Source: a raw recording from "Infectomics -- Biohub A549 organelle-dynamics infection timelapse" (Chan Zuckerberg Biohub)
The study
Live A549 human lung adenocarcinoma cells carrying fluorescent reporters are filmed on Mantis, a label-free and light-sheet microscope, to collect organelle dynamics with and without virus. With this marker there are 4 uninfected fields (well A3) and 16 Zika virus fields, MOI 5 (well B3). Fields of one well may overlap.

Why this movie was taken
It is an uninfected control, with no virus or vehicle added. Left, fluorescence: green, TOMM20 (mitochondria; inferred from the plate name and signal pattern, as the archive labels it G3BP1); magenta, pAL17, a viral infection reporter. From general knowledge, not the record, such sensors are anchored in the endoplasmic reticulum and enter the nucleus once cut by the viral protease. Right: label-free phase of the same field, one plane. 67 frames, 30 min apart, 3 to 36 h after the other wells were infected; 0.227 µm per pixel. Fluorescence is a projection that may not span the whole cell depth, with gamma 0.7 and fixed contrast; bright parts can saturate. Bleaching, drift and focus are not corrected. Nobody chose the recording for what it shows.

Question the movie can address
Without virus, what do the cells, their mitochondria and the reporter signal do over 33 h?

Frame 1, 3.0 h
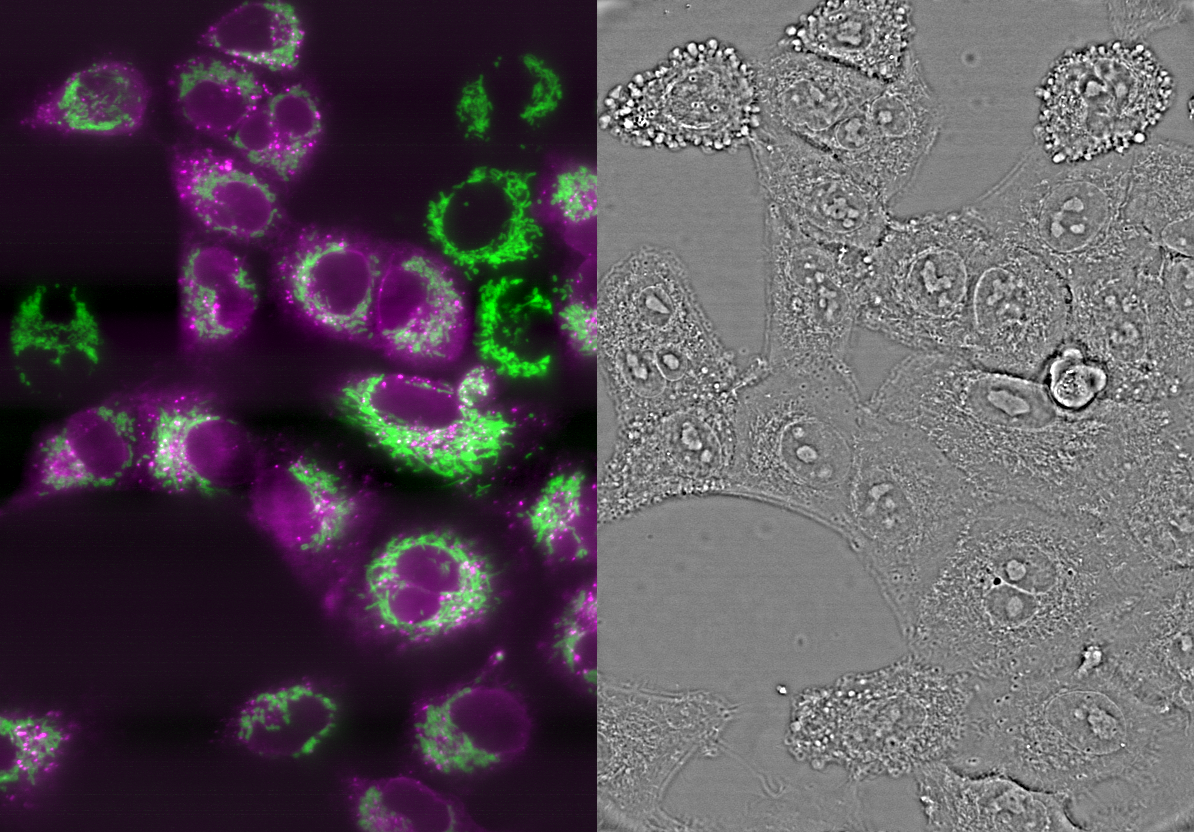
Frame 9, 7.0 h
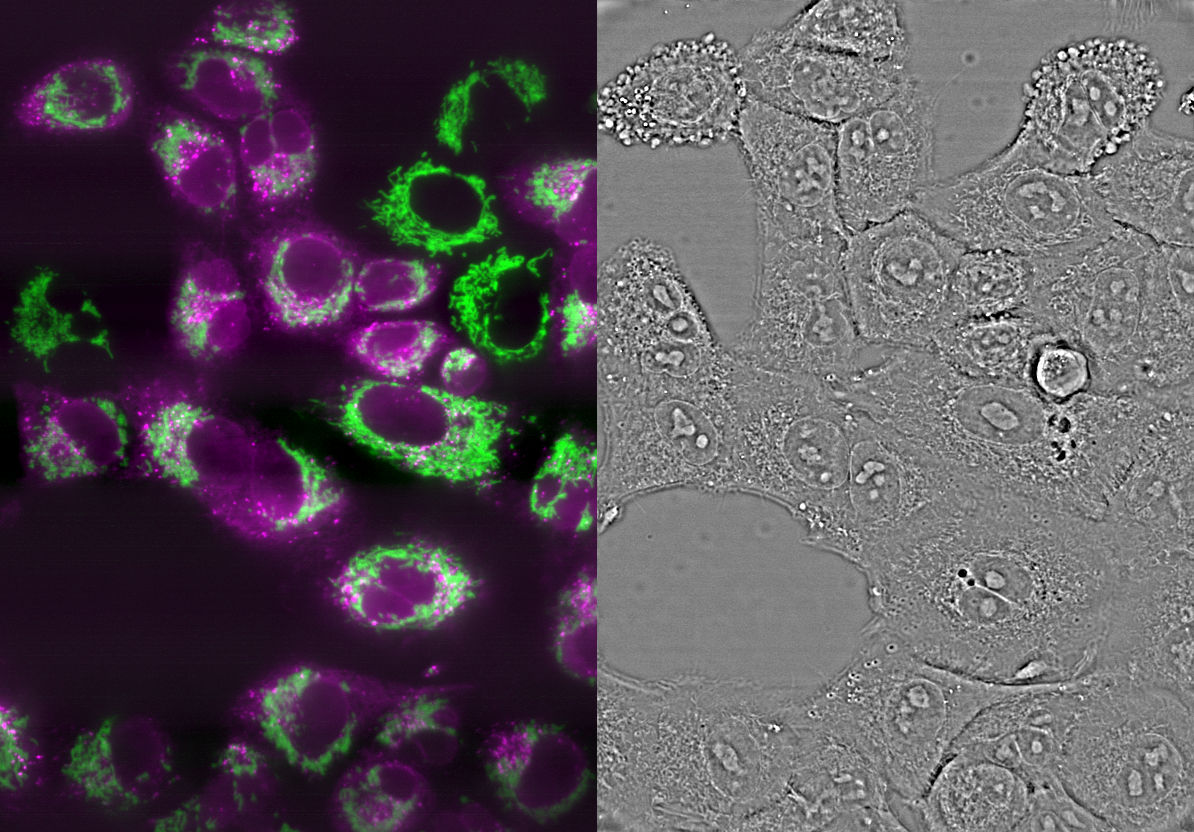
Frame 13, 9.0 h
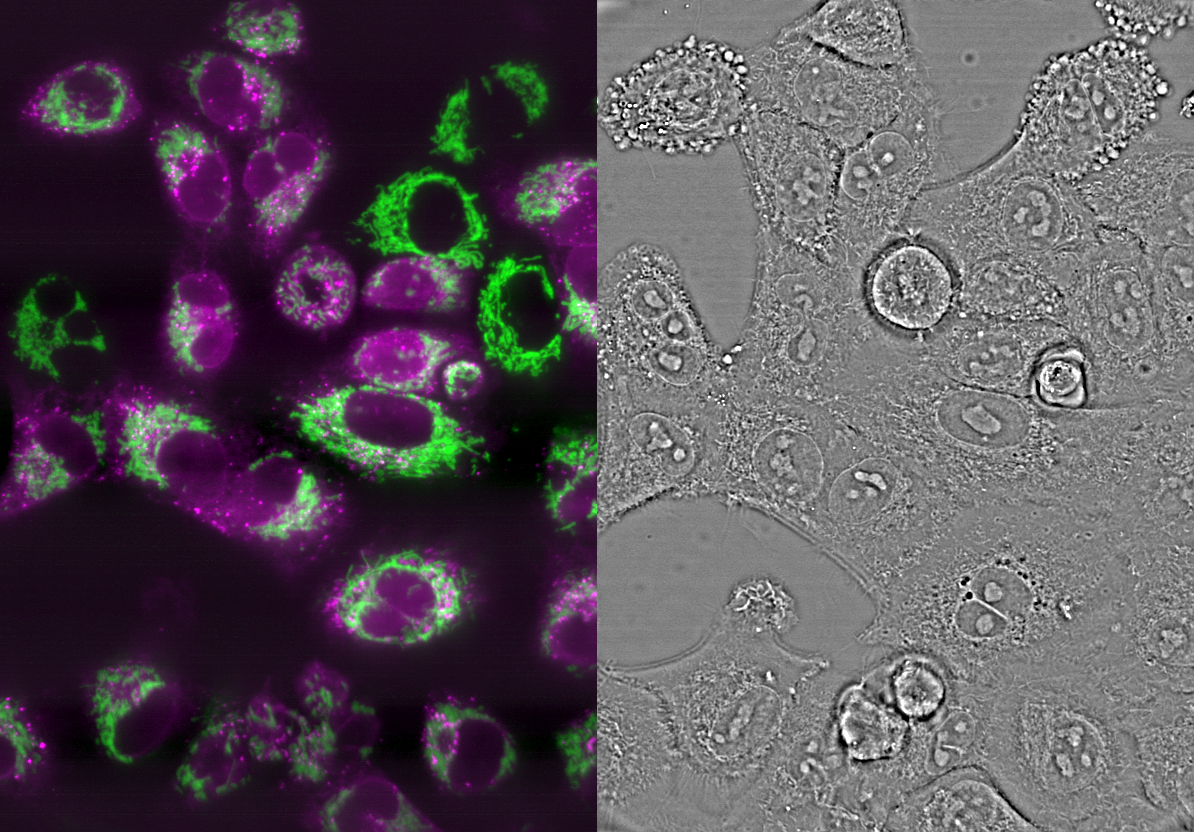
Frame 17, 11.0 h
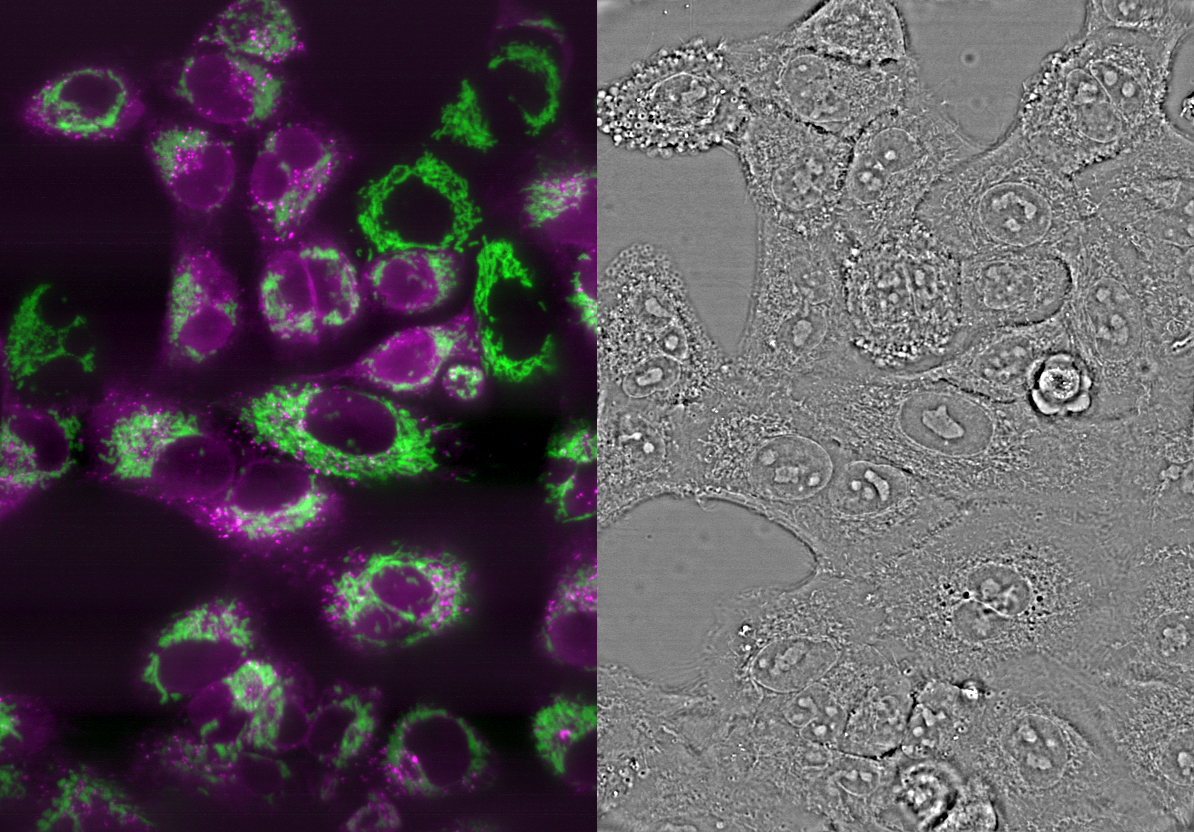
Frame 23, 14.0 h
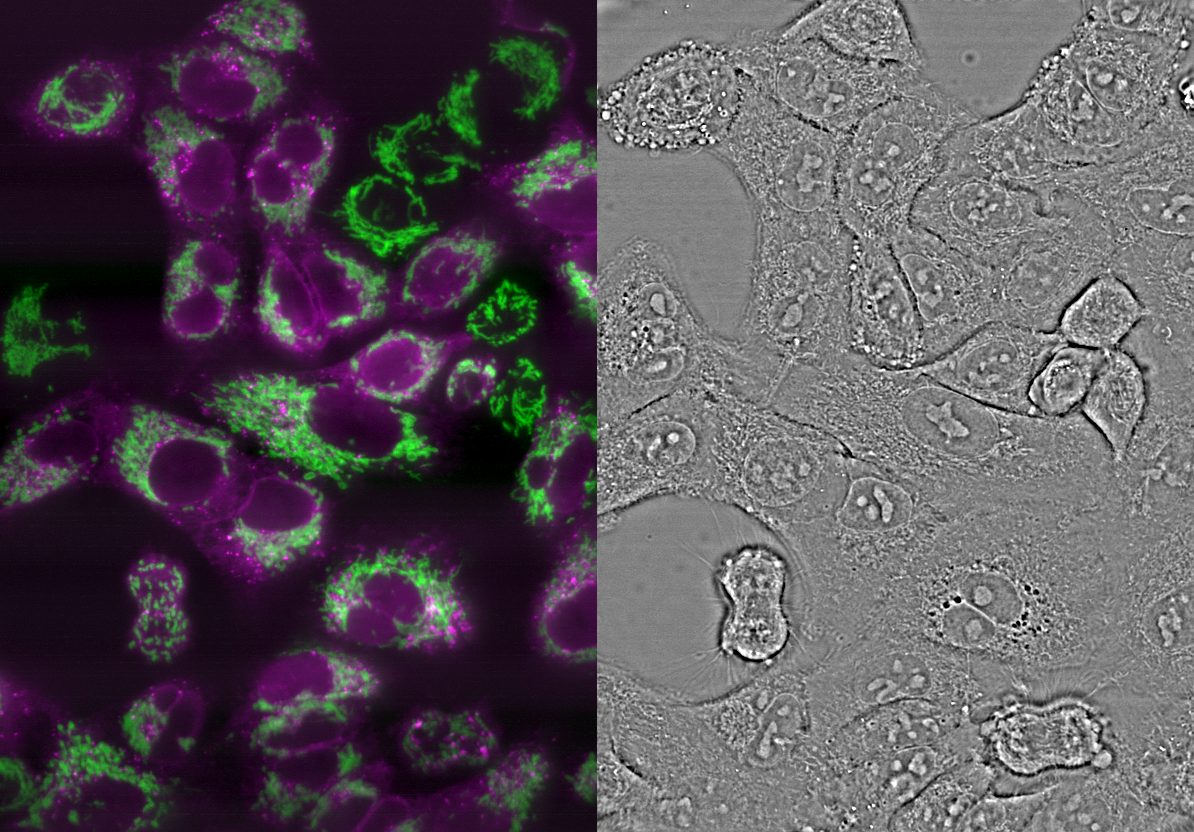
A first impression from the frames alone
Vacuoles build up over 33 h in a cell with a cleft or double nucleus that never divides, while its mitochondria stay threaded. Seen: one or two perinuclear dark vesicles at 3 h become an arc by about 15-19 h and a dense crown of unequal vesicles around both nuclei by 28-36 h. The TOMM20 network tightens and loosens but stays threaded, and it occupies a wider area late than at 20 h. Most neighbours divide. Known: macropinosome or endosome swelling, PIKfyve failure and senescence can vacuolate cells. Inference: long-lived, non-lethal vacuolation, possibly tied to arrest of a binucleate cell. Zika is known to cause vacuolation, so an uninfected example matters for scoring. Defocus could invert the contrast of lipid droplets.

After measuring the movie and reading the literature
Uninfected lung cells slowly fill with vacuoles
In a virus-free culture of lung cancer cells, a cell with two nuclei slowly surrounded itself with fluid-looking bubbles over 33 hours without dying or dividing, but four single-nucleus cells in the same well also gained such bubbles and another two-nucleus cell did not.

An uninfected A549 cell with two abutting nuclei surrounds itself with dark round vacuoles while it neither divides nor dies. The pixels bear this out. The same pair of nuclei is present in all 67 frames. A conservative detector finds one body at 3 h, eight at 19 h and up to 34 at 29 h; their area rises from 1.7 to about 41-69 µm², with no clear net increase after 29 h. Before about 18 h the cell is mostly no darker than the busiest spot elsewhere in its field.

What the vacuoles are is untested. Nucleoli and blebs are bright in this reconstruction, whereas the vacuoles stay black for hours in the same sharp plane and later hold shifting granules. Fluid filling is the simpler reading and endolysosomes or macropinosomes the likely source, by inference. The movie shows one phase plane with fixed contrast, and small droplets in another field do invert with focus, so lipid is not excluded. Fluorescence is a projection: threads seen bending round vacuoles could lie above or below them. Growth over hours across 67 frames is hard to produce by focus drift, since neighbours do not change.

The suggested tie to binucleation fails on counts. Five vacuolated cells were found in three of four uninfected fields; four have one nucleus. Of two binucleate cells followed, one stayed almost free of vacuoles after apparently regressed cytokinesis. Two of the five are daughters of divisions within the movie, at about 6 h and 9.5 h. A link to long interphase is not refuted: three of five never divided in 33 h, the daughters vacuolated 20-25 h after division, and none divided afterwards. How often non-vacuolated cells go undivided was not counted.

Other measurements cut against a tidy story. The mononucleate cell of A_3_000001 peaks near 22 h and partly recedes, and its mitochondrial thread index falls. In the target the mitochondrial area grows but its radius barely does.

Two of 16 Zika fields were opened; neither shows such a crown, too few to compare. The cells are simply background that a vacuolation score should allow for.

The record mentions no vacuoles. The nearest paper opened, PMC10803372, reports fewer than 3% of vehicle-treated cells vacuolated at 24 h, and a review accepts spontaneous vacuolization (PMC5342458). Left as new is only the history of five single cells from one well, without a known cause.

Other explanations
1. Lipid droplets with inverted contrast (about 15%). For: small droplets in A_3_000000 switch between bright and dark-cored, so focus can invert small bodies, and one of the vacuolated cells carried many such droplets before its vacuoles; no dye, one plane. Against: large vacuoles stay black for hours in a plane where nucleoli and nuclear rims are sharp and bright; moving granules inside. 2. Binucleation as the cause (about 3%): 4 of 5 vacuolated cells are mononucleate; 1 of 2 followed binucleate cells has none. 3. Prolonged interphase or senescence as contributor (about 40%, compatible with the main explanation). For: 3 of 5 never divided, 0 of 5 divided afterwards. Against: 2 of 5 had divided within the movie. The needed test, the share of non-vacuolated cells that also never divide, was not run; no senescence marker. 4. Dilated ER or paraptosis (about 7%). pAL17 is slightly lower at vacuole centres with a weak broad rim (52 to 62 in the target), so it neither shows nor excludes an ER membrane; no death seen. 5. Swollen mitochondria (under 2%): threads run between vacuoles. 6. Phototoxicity, medium or reporter expression as trigger (about 15%): not testable.

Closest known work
Nearest: PMC10803372 (opened, passages): fewer than 3% of DMSO-treated cells were vacuolated at 24 h, with A549 among the lines in that figure; PIKfyve inhibition by SB203580 gives reversible late-endosome/lysosome vacuoles. Same: low background vacuolation without an inducer. Differs: end-point count, no single-cell history; left as new is only the time course and division history of 5 cells. PMC11599563 (opened, passages): 48% of control 3T3 cells had at least 1 vacuole and 24% at least 5; hypotonicity-induced vacuoles build up over hours, mostly LAMP1-positive. Differs: other cells, imposed ionic change. PMC5342458 (opened, passages): review stating that vacuolization can develop spontaneously. PMC9267113 (opened, passages): drug-induced macropinosome vacuoles in A549. PMC5085087 (opened, passages): quiescent A549 make lipid droplets, then multilamellar bodies, over weeks; relevant to the lipid rival. PMC9555206 (abstract opening only): Zika-induced vacuoles in neural progenitors.

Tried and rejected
Whole-frame blob score did not separate vacuolated cells from edges; replaced by a shape-filtered detector checked by overlay, which undercounts. Green-minimum-against-shift test uninformative, as its minimum lay at the search edge, so exact registration of the two panels was not proved; the radial profile was used. Measurements against the first version of this report: the A_3_000001 cell peaks (52 µm² at 22 h, largest 3.8 µm) and then falls to 27 µm² at 36 h, so its vacuolation partly recedes; its thread index falls from 107 to 26 µm, so 'mitochondria stay threaded' is claimed for the target only, by eye. Its pAL17 also falls (61 to 35). The vacuole-free binucleate cell was not 0-1 throughout. The mononucleate daughter in the main movie is mild and lies beside a dying cell. Not measured: total cells, so no rate is claimed; division history of non-vacuolated cells. Searches linking spontaneous vacuolation to binucleation or senescence gave no direct match among titles and openings.

